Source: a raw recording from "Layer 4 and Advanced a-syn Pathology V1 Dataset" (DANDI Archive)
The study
Alpha-synuclein preformed fibrils, which seed Lewy-like aggregates, were injected into mouse primary visual cortex (V1), and neuronal calcium was imaged there in vivo months later. The files do not say whether a given mouse got fibrils or was a control.

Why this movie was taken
It is one of many recordings following V1 activity at an advanced stage, in visual stimulation and spontaneous runs. Live Thy1-jRGECO1a mouse 1161, 12 months after injection; run labelled DG, read as drifting gratings, stimulus times not stored. Two-photon imaging of jRGECO1a, a red calcium indicator in excitatory neurons, brighter when they fire; it does not label aggregates. Left: fluorescence, fixed contrast. Right: same field, dF/F against each pixel's 30th percentile in this clip, 0% (black) to +48% (white); fine speckle is noise, embossed edges are tissue motion. Raw frames 17-616 of 1500 at 10 Hz, 4 averaged per frame (0.4 s), 150 frames, 0 to 59.6 s. Rigidly aligned and smoothed in time and space, so brief events are blurred; bleaching not corrected. Spatial scale not recorded; the view may be rotated or mirrored. The recording was not chosen for its content and may be uneventful.

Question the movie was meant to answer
Does jRGECO1a fluorescence in V1 change during this run and, if so, where, when and over how much of the field?

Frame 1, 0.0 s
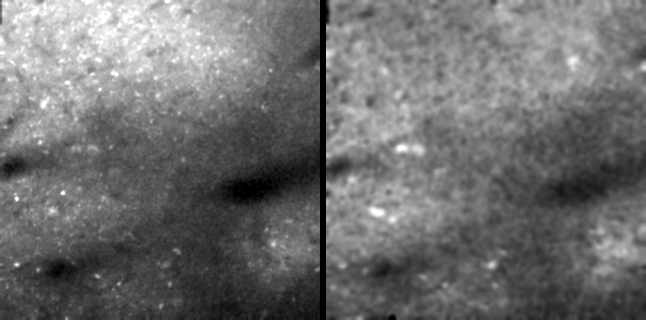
This is excitatory circuitry in the visual cortex of a living mouse, a year after injection. Pyramidal cell bodies sit in neuropil, a felt of dendrites, axons and synapses, fed by blood vessels. When these neurons spike, calcium enters through voltage-gated channels and binds jRGECO1a, which brightens and then fades over hundreds of milliseconds as calcium is pumped out. In healthy V1, drifting gratings drive sparse subsets of neurons tuned to orientation and direction, while arousal and locomotion shift the whole network. The run asks how much of that activity remains at this late stage, though neither fibril treatment nor stimulus timing is known for this mouse.

Diffuse neuropil signal dominates, with few clear cell bodies; the dark, soft-edged bands are probably vessels absorbing light above the plane. The bright puncta may be lysosomes packed with unresponsive jRGECO1a, which accumulates there in V1 neurons (PMC4846379), lipofuscin in an old brain, or processes. The tissue already sits nearly 30% above its own low reference across the field, and by a similar proportion beneath the vessel shadows, which look weaker in dF/F mainly because dim areas are damped. Shared network activity could do this, although early bleaching or a focus shift could contribute. Against it, a neighbouring pair of compact structures and another beyond the nearby vessel stand out near the top of the range, probably active somata or dendrites with raised calcium.

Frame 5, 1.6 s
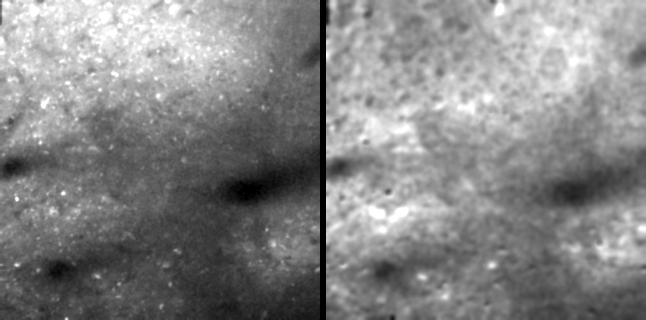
The local network moves into a shared rise in activity. The neuropil signal first sags slightly at 0.4 s, then climbs about 10% across the whole field by 1.6 s, by similar proportions in most regions. Many axons and dendrites are probably loading with calcium together, driven by a grating or by a change in arousal; without stimulus times these can't be separated, and in other work V1 neuropil is both driven reliably by gratings and coherent over at least 200 µm without them (PMC5519560). Bleaching can only dim the indicator, so it can't explain this climb. The bright puncta do not brighten with it, which argues against a change in illumination; the vessels are no guide, because their weak dF/F comes from damping of dim areas.

Individual elements keep their own timing. The neighbouring pair fades by 0.8 s as its calcium is probably cleared, while new compact structures, likely somata or dendrites, light up before the neuropil has risen much. One of these peaks near 1.2 s and is already falling at 1.6 s, while the cluster beyond the vessel recruits an adjacent bright spot. Sparse firing thus rides on the population rise.

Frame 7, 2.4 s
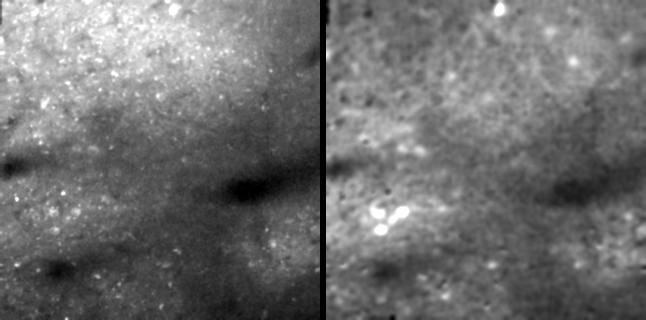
The shared rise is ending while a few local elements keep firing. Neuropil calcium eases at 2.0 s, then drops across most of the field by 2.4 s, clearly in the upper tissue and beside the large vessel. A fall within about a second fits many axons and dendrites quieting together as calcium is pumped out and jRGECO1a unbinds it. Bleaching would be slower and would not follow such a rise, though a brief focus shift could add to it.

The cluster beyond the vessel does the opposite: its lower member, faint at 1.6 s, brightens strongly by 2.0 s, and at 2.4 s three or four compact spots stand at the top of the range. They are probably neighbouring neurons sharing input, or branches of one cell. A spot near the field's upper edge also strengthens, and another in the upper tissue stays lit as its surroundings dim. Their opposite course to the neuropil argues for local spiking rather than a field-wide artefact.

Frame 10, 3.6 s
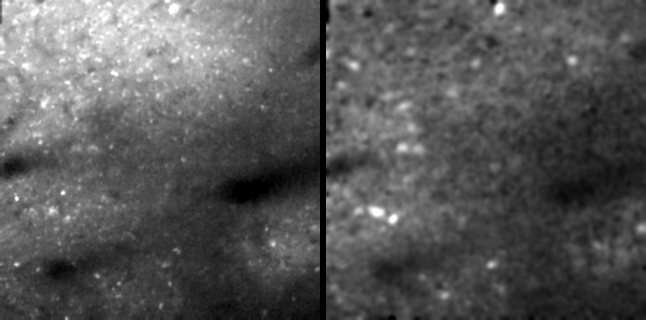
The population is quieting from its first rise, but is not at rest. Neuropil calcium keeps falling through 3.6 s, lowest in the tissue between the upper region and the large vessel, yet the field still sits almost 20% above its low reference. The decline takes about 0.8 s to reach halfway, longer than jRGECO1a's own decay after a brief burst (half-decay 110-180 ms in Thy1 lines, PMC6181368), so input to these axons and dendrites probably tapers off rather than stopping at once. A slow focus drift could add to it.

The cluster beyond the vessel now breaks up: its lower and far members fade by 3.2 s and are nearly gone at 3.6 s, while two others stay bright. This staggered decay favours separate neurons over branches of one cell, without excluding local dendritic calcium. In the upper tissue, a neighbour of the persistent spot lights up at 2.8 s and is lost by 3.6 s, probably a short burst. The spot at the upper edge stays high, suggesting repeated spiking there despite the quieter network.

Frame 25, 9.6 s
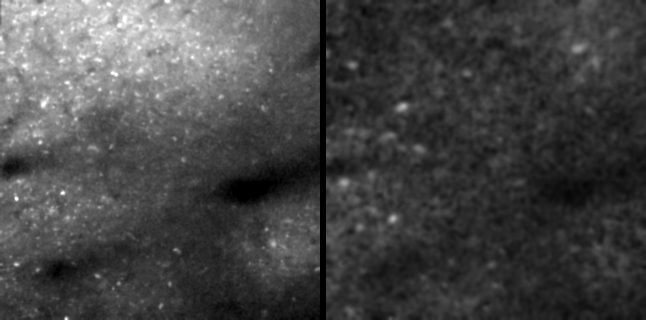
The network keeps receiving small waves of input on a falling level. Neuropil calcium rebounds by about 4% across most of the field by 4.8 s, eases by 5.6 s, lifts slightly again near 8.0 s, mainly in the upper tissue, and reaches its lowest level so far at 9.6 s. Shared input to these axons and dendrites probably arrives in waves and then wanes, although bleaching or focus drift could deepen the slow decline beneath them.

Sparse neurons fire within this. One in the mid-upper tissue and another nearer the large vessel light up at 4.8 s, go dark by 6.4 s, relight together at 7.6 s, peak at 8.0 s and fade by 8.8 s, so both bouts coincide with the neuropil waves. Their repeated pairing suggests common drive, whether visual or internal. At 7.6 s a thin process joins the first, probably its dendrite loading with calcium.

Beyond the smaller vessel, one of the two surviving cluster members fades after about 5 s, while the other brightens again near 7.2 s, further favouring separate cells. By 9.6 s only a few weak spots remain.

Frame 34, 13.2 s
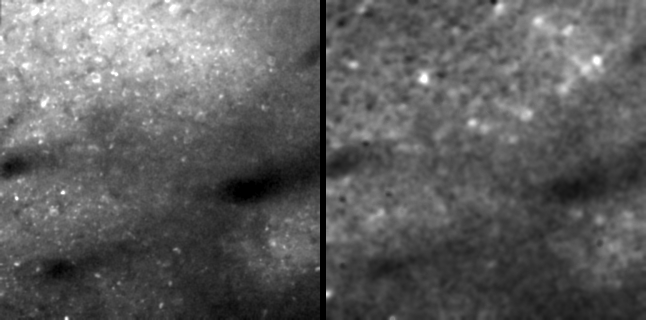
The network falls to its quietest point yet, then surges. Neuropil calcium partly recovers by 10.4 s, sinks to a new low at 12.0 s, and climbs across most of the field by 12.8 s and further at 13.2 s, about 17% above that low. Many axons and dendrites are probably loading together as a strong shared input arrives, from a grating or from arousal. The stable puncta do not brighten with the surge, so extra calcium signal in the diffuse neuropil explains it better than illumination or refocusing. The reversal also shows that the fall to 12.0 s was not simply bleaching, though the slower downward trend could still include some.

A different set of neurons now carries the sparse activity. A soma-sized source in the upper tissue strengthens by 10.8 s, lingers at 12.0 s with a neighbour, then is lost as a nearby cell brightens sharply at 12.8 s. By 13.2 s, a spot above the large vessel has a faint tail, probably a soma with its dendrite. Farther up, a diagonal chain of spots lights along a thin line, perhaps one dendrite or several adjacent cells.

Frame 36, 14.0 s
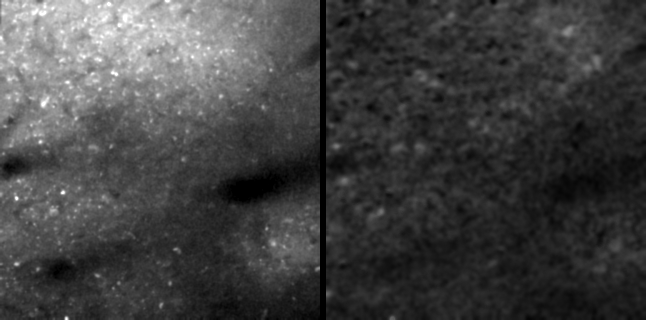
The shared surge collapses almost as quickly as it arose. Neuropil calcium eases at 13.6 s, then drops across nearly the whole field by 14.0 s, in the tissue under the vessel shadows as much as elsewhere. Input to these axons and dendrites probably stops fairly abruptly, unlike the tapering decline around 3 s, leaving calcium to be pumped out and jRGECO1a to unbind it. Thy1-jRGECO1a neurons lose half their signal within 110-180 ms after a grating response (PMC6181368), so the steep second step is within the indicator's reach. The embossed texture in the upper tissue reflects a small tissue offset already present at the 13.2 s peak, so it does not explain the fall.

Some neurons quiet before the neuropil does. The sharply bright cell in the upper tissue and the tailed source above the large vessel lose much of their signal by 13.6 s, consistent with short bursts, while a nearby pair lasts slightly longer. The diagonal chain dims more slowly, its spots fading broadly together and leaving weak remnants at 14.0 s; this fits one dendrite or adjacent cells sharing input.

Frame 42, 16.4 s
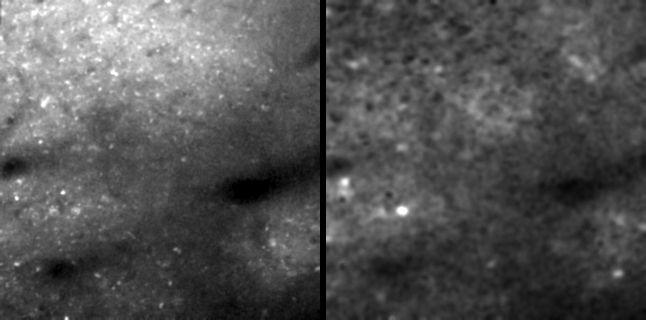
The network quiets again, then is driven within about two seconds. Neuropil calcium bottoms out at 14.4 s, close to but not below its 12.0 s low, starts to lift at 14.8 s, climbs by 15.2 s, pauses at 15.6 s and rises further through 16.4 s. The low continues after the embossed texture has largely gone, so real quieting probably accounts for the fall. The new rise, about 11%, is uneven: neuropil between the smaller vessels and a patch in the mid-upper tissue strengthen most, fitting shared but regionally weighted input.

Individual cells join in sequence. Compact sources in the upper tissue are lit by 15.6 s and weaken by 16.4 s. A soma-sized source beyond the smaller vessel, faint at 15.6 s, brightens abruptly at 16.0 s and reaches the top of the range, probably a burst of spikes; it sits where one of the cluster members fired at 2.0-2.4 s. Nearer that vessel, another climbs more gradually and gains a neighbour at 16.4 s.

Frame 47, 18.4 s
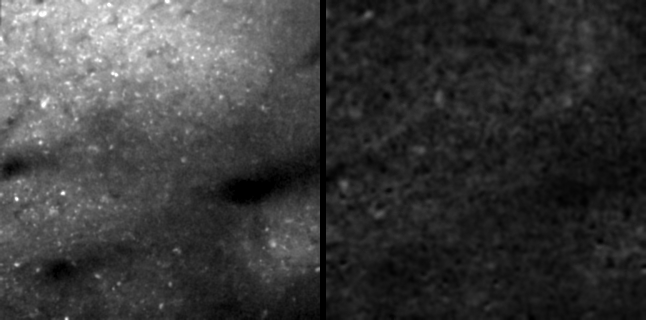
The driven episode fades, and the population quiets more gradually than at 14 s. Neuropil calcium holds near its peak at 16.8 s, eases through 17.6 s, then drops across the whole field by 18.4 s, to roughly half its peak elevation but still several percent above reference. Shared input probably wanes over more than a second rather than stopping at once. No strong embossing accompanies this drop, so lateral motion is an unlikely main cause.

Cells hand activity on during the plateau. Beyond the smaller vessel, the bursting soma loses most of its signal within 0.8 s, as expected for calcium clearance after a short burst, while its neighbour brightens at 16.8 s and lasts past 17.6 s, suggesting a separate cell firing later. The source nearest the vessel fades more slowly, probably from continued spiking. New compact sources light in the upper tissue at 17.2 s, and others beyond the large vessel at 17.6 s. A faint, thin line, probably a dendrite or axon, emerges at 18.0 s as the neuropil dims.

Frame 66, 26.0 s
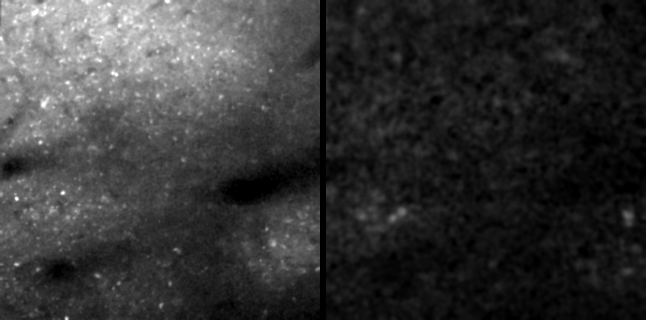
The network makes two shared surges of similar size, with a quiet gap between. Neuropil calcium sinks by 19.6 s, climbs about 9% across nearly the whole field to a plateau at 20.8-21.2 s, falls by 22.4 s and is nearly silent at 23.6 s. It then rises again by about 9% from that low, peaking at 25.6 s before dropping steeply at 26.0 s. The second surge looks weaker only because it starts from a lower level. Many axons and dendrites probably receive brief common input each time, whether visual or arousal-related. The last four surges peak 3 to 5 s apart, which would suit a timed stimulus but is too few to show one.

Individual cells do not simply follow these waves. A compact source beside the small vessel at the field's edge peaks at 19.6 s, in the lull, and barely stands out during the first surge. An upper-tissue source is visible from 19.6 through 23.6 s, which fits repeated spiking better than one burst. Between the smaller vessels, the cell that burst at 16.0 s is lit again by 24.0 s, ahead of most of the second rise, and gains a neighbour; at 26.0 s this pair and a source beyond the large vessel carry most of the activity.

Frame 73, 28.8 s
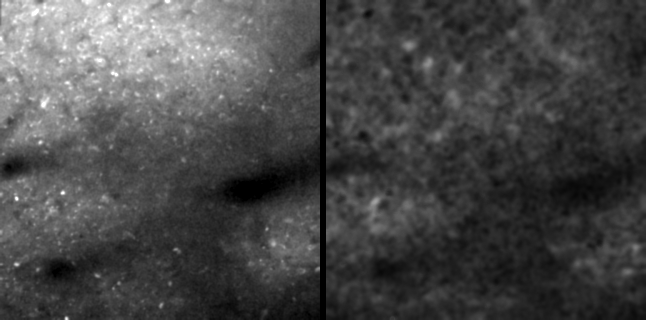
The network falls silent, then is swept into another shared surge. Neuropil calcium drops to or below reference across almost the whole field by 26.4 s, and the adjacent pair and the source beyond the large vessel nearly vanish with it. The 5% loss within 0.4 s is compatible with the fast decay of this indicator, and the stable puncta keep their brightness through it, so quieting axons and dendrites explain it better than a focus shift. The low lasts through 26.8 s, lifts slightly at 27.2 s and dips again at 27.6 s.

A compact source in the mid-upper tissue, probably a soma, lights at 28.0 s while the neuropil is still low. It peaks at 28.4 s as axons and dendrites load together across the field, then fades by 28.8 s while the neuropil peaks about 12% above its low, suggesting a short early burst. Other upper-tissue sources remain lit. The rise is strongest between the smaller vessels. It comes about 3 s after the surge that ended at 26.0 s, so recurrent shared input continues, visual or arousal-related.

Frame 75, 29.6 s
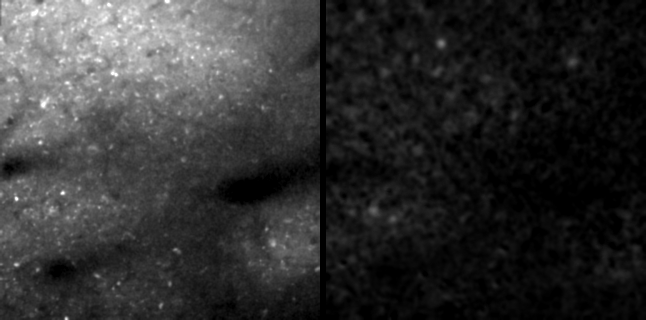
The shared surge dies away, heading back toward the quiet that preceded it. Neuropil calcium falls across the field at 29.2 s and by 29.6 s is down to a few percent above reference, with weak signal lingering in the upper tissue and near the smaller vessel. The fall takes about 0.6 s to reach halfway, slower than this indicator decays after a brief burst, so synchronized input to these axons and dendrites has probably waned over several hundred milliseconds, leaving calcium to be cleared.

A few elements run against the decline. One compact source in the upper tissue appears at 29.2 s and stands out more at 29.6 s, while a second, farther along that tissue, stays lit; both hold position, favouring local firing over motion. Earlier upper-tissue sources mostly fade. Beyond the smaller vessel, an elongated source shrinks to a weak spot, probably as its calcium is cleared.

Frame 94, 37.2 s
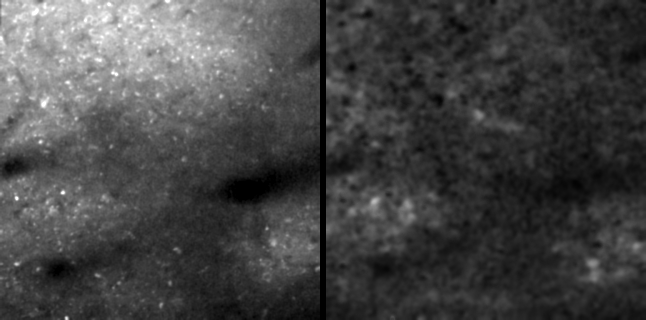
The network passes through its deepest quiet so far, with two small recoveries, then surges. Neuropil calcium is near or below reference by 30.4 s, lifts about 5% at 31.2 s, mostly in the upper tissue, then sinks below reference everywhere by 32.8 s, its lowest yet. It creeps back up to a small peak at 35.2 s and pauses at 36.0 s. Shared input to these axons and dendrites has probably withdrawn for several seconds, and few sources remain. The large vessel's shadow looks longer in the lull only because dimmer tissue around it drops below the display range.

Between 36.0 and 37.2 s, neuropil calcium rebounds nearly everywhere, most strongly between the smaller vessels and beyond the large one. The tissue hardly moves during this climb, which favours renewed common drive, visual or arousal-related. Compact sources, probably somata, light up in both strong patches. In the mid-upper tissue, a bright spot continues into a thin process, probably a soma and its dendrite loading with calcium together; it lies where a cell fired at 4.8, 7.6-8.0 and 16.8-17.2 s, so the same neuron is probably being recruited again.

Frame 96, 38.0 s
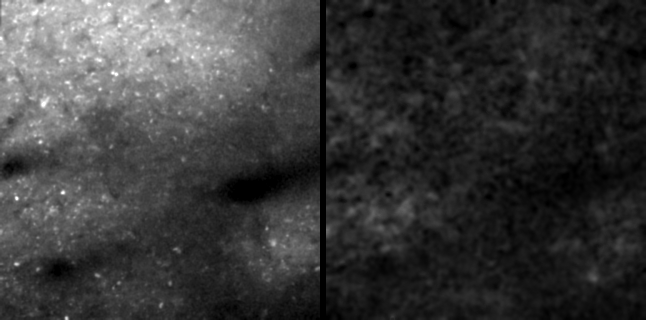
The shared surge peaks briefly, then collapses across the field. Neuropil calcium tops out at 37.6 s, then falls by about 4% to 38.0 s, lingering most in the left tissue and between the smaller vessels. Common input to these axons and dendrites has probably stopped. A loss of this size within 0.4 s is not too fast for Thy1-jRGECO1a, which halves its signal within 110-180 ms after a grating response (PMC6181368), so no focus shift is needed to explain it.

Single elements had already diverged during the peak. Of the two brightest sources between the smaller vessels, one dims by 37.6 s while the other holds, suggesting separate cells; both are faint by 38.0 s. Beyond the large vessel, only one member of the compact group still stands out.

In the mid-upper tissue, the bright spot is nearly gone by 37.6 s, while the thin process persists and remains faintly visible at 38.0 s. Thin dendrites usually clear calcium faster than somata, so this weakens my earlier reading of one soma with its dendrite; they may belong to different cells.

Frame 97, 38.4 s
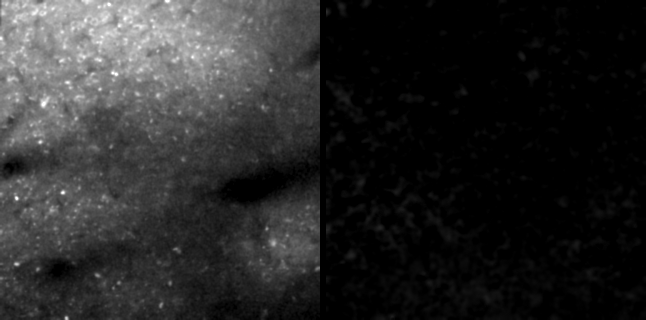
The network drops back into near-silence, completing the collapse that began at 38.0 s. Neuropil calcium falls to or below reference almost everywhere by 38.4 s, leaving only faint patches between the smaller vessels and in the adjoining tissue, where the surge was strong. Shared input to these axons and dendrites has probably stopped, and the patches may be the last calcium being cleared.

Individual sources fade with the population: the compact source beyond the large vessel and the thin mid-upper process both vanish, and only a trace remains of a spot in the upper tissue. None visibly keeps firing against the decline.

This second step is the steeper one, about 7% in 0.4 s, but calcium clearance can account for it. The tissue does not shift, and from 37.6 to 38.4 s the diffuse signal falls 11% while the stable puncta change by only about 1%, as expected if neuropil calcium falls and not if focus or illumination changes. The large vessel's shadow lengthens only because its dimmed margins pass below the display range.

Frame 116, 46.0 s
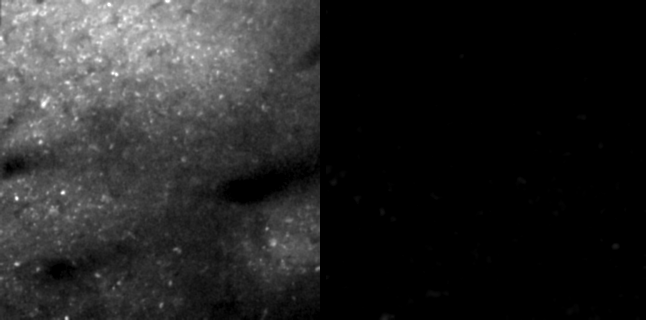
The network alternates between silence and two field-wide surges. Neuropil calcium sits at its floor at 39.6 s, jumps about 10% by 40.4 s, strongest in the upper tissue, and fades from 40.8 s, with a small echo at 42.0 s. From a new low at 42.8 s it climbs about 14% to 44.8 s, then is gone by 46.0 s. Both rises start below reference, so dF/F shows only their tops; measured from the preceding lows they match earlier surges. Common input to these axons and dendrites thus seems to keep arriving with little loss of strength, from gratings or from arousal, on a baseline lowered by bleaching, drift or less ongoing activity.

Sparse sources keep changing. Two compact upper-tissue sources, probably somata, are lit at 40.8 s and gone by 42.4 s, when others appear there and near the large vessel's tip. During the 44.8 s surge, a source beside the small vessel at the field's edge strengthens, and in the mid-upper tissue a short chain lights, including the place where a cell fired at 4.8, 8.0, 17 and 37 s. By 46.0 s only faint specks remain, the clearest beyond the large vessel.

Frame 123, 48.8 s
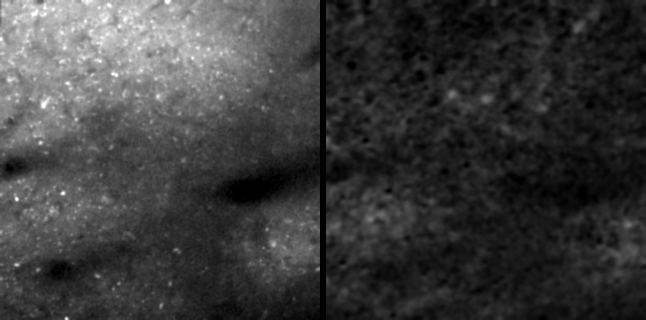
The network stays near silence, then begins another shared surge. Neuropil calcium lifts by about 5% at 46.8 to 47.2 s, with only its top showing in the upper tissue, and recedes by 48.0 s, probably because a weak input failed to build. It then climbs across most of the field at 48.4 s and further at 48.8 s. The strongest patches, between the smaller vessels and beyond the large one, are those that led the surge at 37.2 s. Common drive to these axons and dendrites, visual or arousal-related, may be repeatedly weighted toward them. The tissue does shift slightly between 47.6 and 48.8 s, so small dark pits and some local edges are movement.

One compact source in the upper tissue, probably a soma, is already faintly lit at 48.0 s, strengthens at 48.4 s and stands out less at 48.8 s as the neuropil rises, so it seems to lead the population. Two other mid-upper sources emerge clearly only at 48.8 s, suggesting later recruitment.

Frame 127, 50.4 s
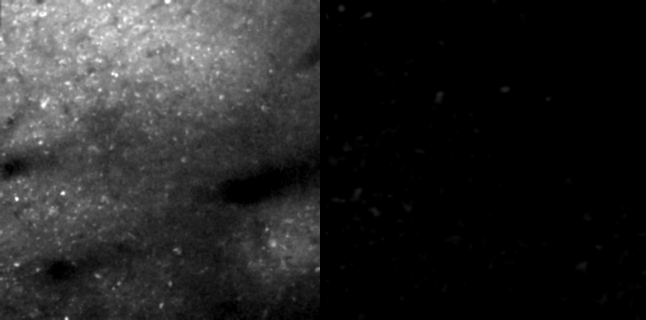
The shared surge ends in stages, and the network returns to near-silence. Neuropil calcium holds at its plateau through 49.2 s, eases by 49.6 s, then fails unevenly. By 50.0 s it is nearly gone around and beyond the large vessel but lingers between the smaller vessels and in the adjoining tissue, before dropping below reference almost everywhere at 50.4 s. Common input to these axons and dendrites probably wanes first on the large-vessel side, although a slight tilt could produce a similar gradient. The fall, slower than the last one, leaves the stable puncta unchanged and involves no lateral shift, so it probably reflects falling neuropil calcium.

Neighbouring cells drop out separately. Of the two mid-upper sources, one strengthens at 49.2 s and outlasts its partner, which fades by 49.6 s; a spot beside the survivor emerges as it dims and remains faintly lit at 50.4 s. Two compact sources between the smaller vessels stand out as the neuropil recedes, leaving weak traces, probably residual calcium in somata or dendrites.

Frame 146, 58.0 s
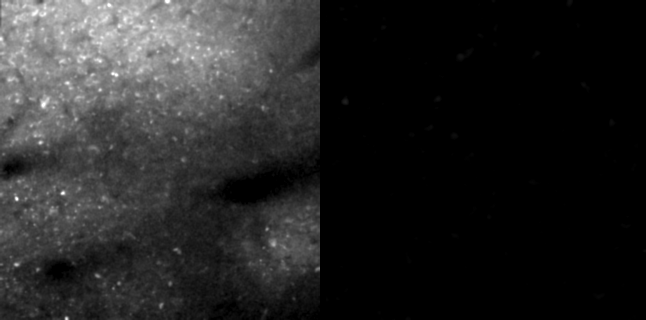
The network makes two more shared rises from a very low floor. Neuropil calcium reaches a new low at 51.2 s, climbs about 14% to a broad peak at 53.6 s, and by 54.4 s survives only faintly, mainly around the smaller and large vessels. A faint upper-tissue signal at 55.6 s precedes a second rise of about 8%, which peaks at 56.4 s, is already falling at 56.8 s and is gone by 58.0 s; it is weakest in the upper tissue on the large vessel's side. The first rise is as large as most earlier surges but looks modest because it starts below reference. Both favour the neuropil between the smaller vessels and, less strongly, beyond the large one, supporting repeated, regionally weighted input, visual or arousal-related. The shifting extent could also reflect tilt or focus change.

A mid-upper source, probably the same soma that outlasted its partner at 49.2 s, is faintly lit at 51.6 s and brightens through 52.8 s, ahead of the neuropil peak. Between the smaller vessels, one source persists from 52.8 to 54.4 s, and the same cell or a close neighbour lights at 56.8 s. Only isolated specks remain at 58.0 s.

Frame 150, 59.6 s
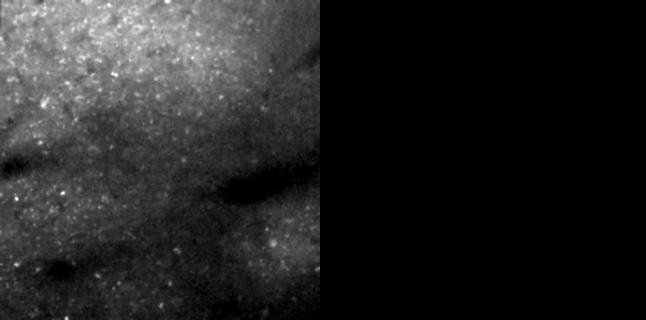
The network ends the clip at its floor. The isolated specks left at 58.0 s are gone by 58.4 s, when two faint ones appear at the far edge of the upper tissue; these weaken at 58.8 s and vanish by 59.2 s. They are too weak to call firing. Diffuse signal drops about 7% from 58.0 s to its lowest level of the clip at 59.2 s, and at 59.6 s has stopped falling without a clear recovery. Shared input to these axons and dendrites has probably withdrawn again.

The stable puncta, measured above their surroundings, lost only about 6% over the clip while the diffuse signal around them lost nearly a quarter, and they did not follow its swings. That fits lipofuscin or lysosomal jRGECO1a that no longer responds to calcium (PMC4846379).

Across the run, V1 shows repeated field-wide calcium surges with sparse local sources that become rarer. The surges tend to recur about every 4 s, which suggests timed gratings, though missed and extra waves leave room for arousal. Whether fibrils altered them remains unresolved.

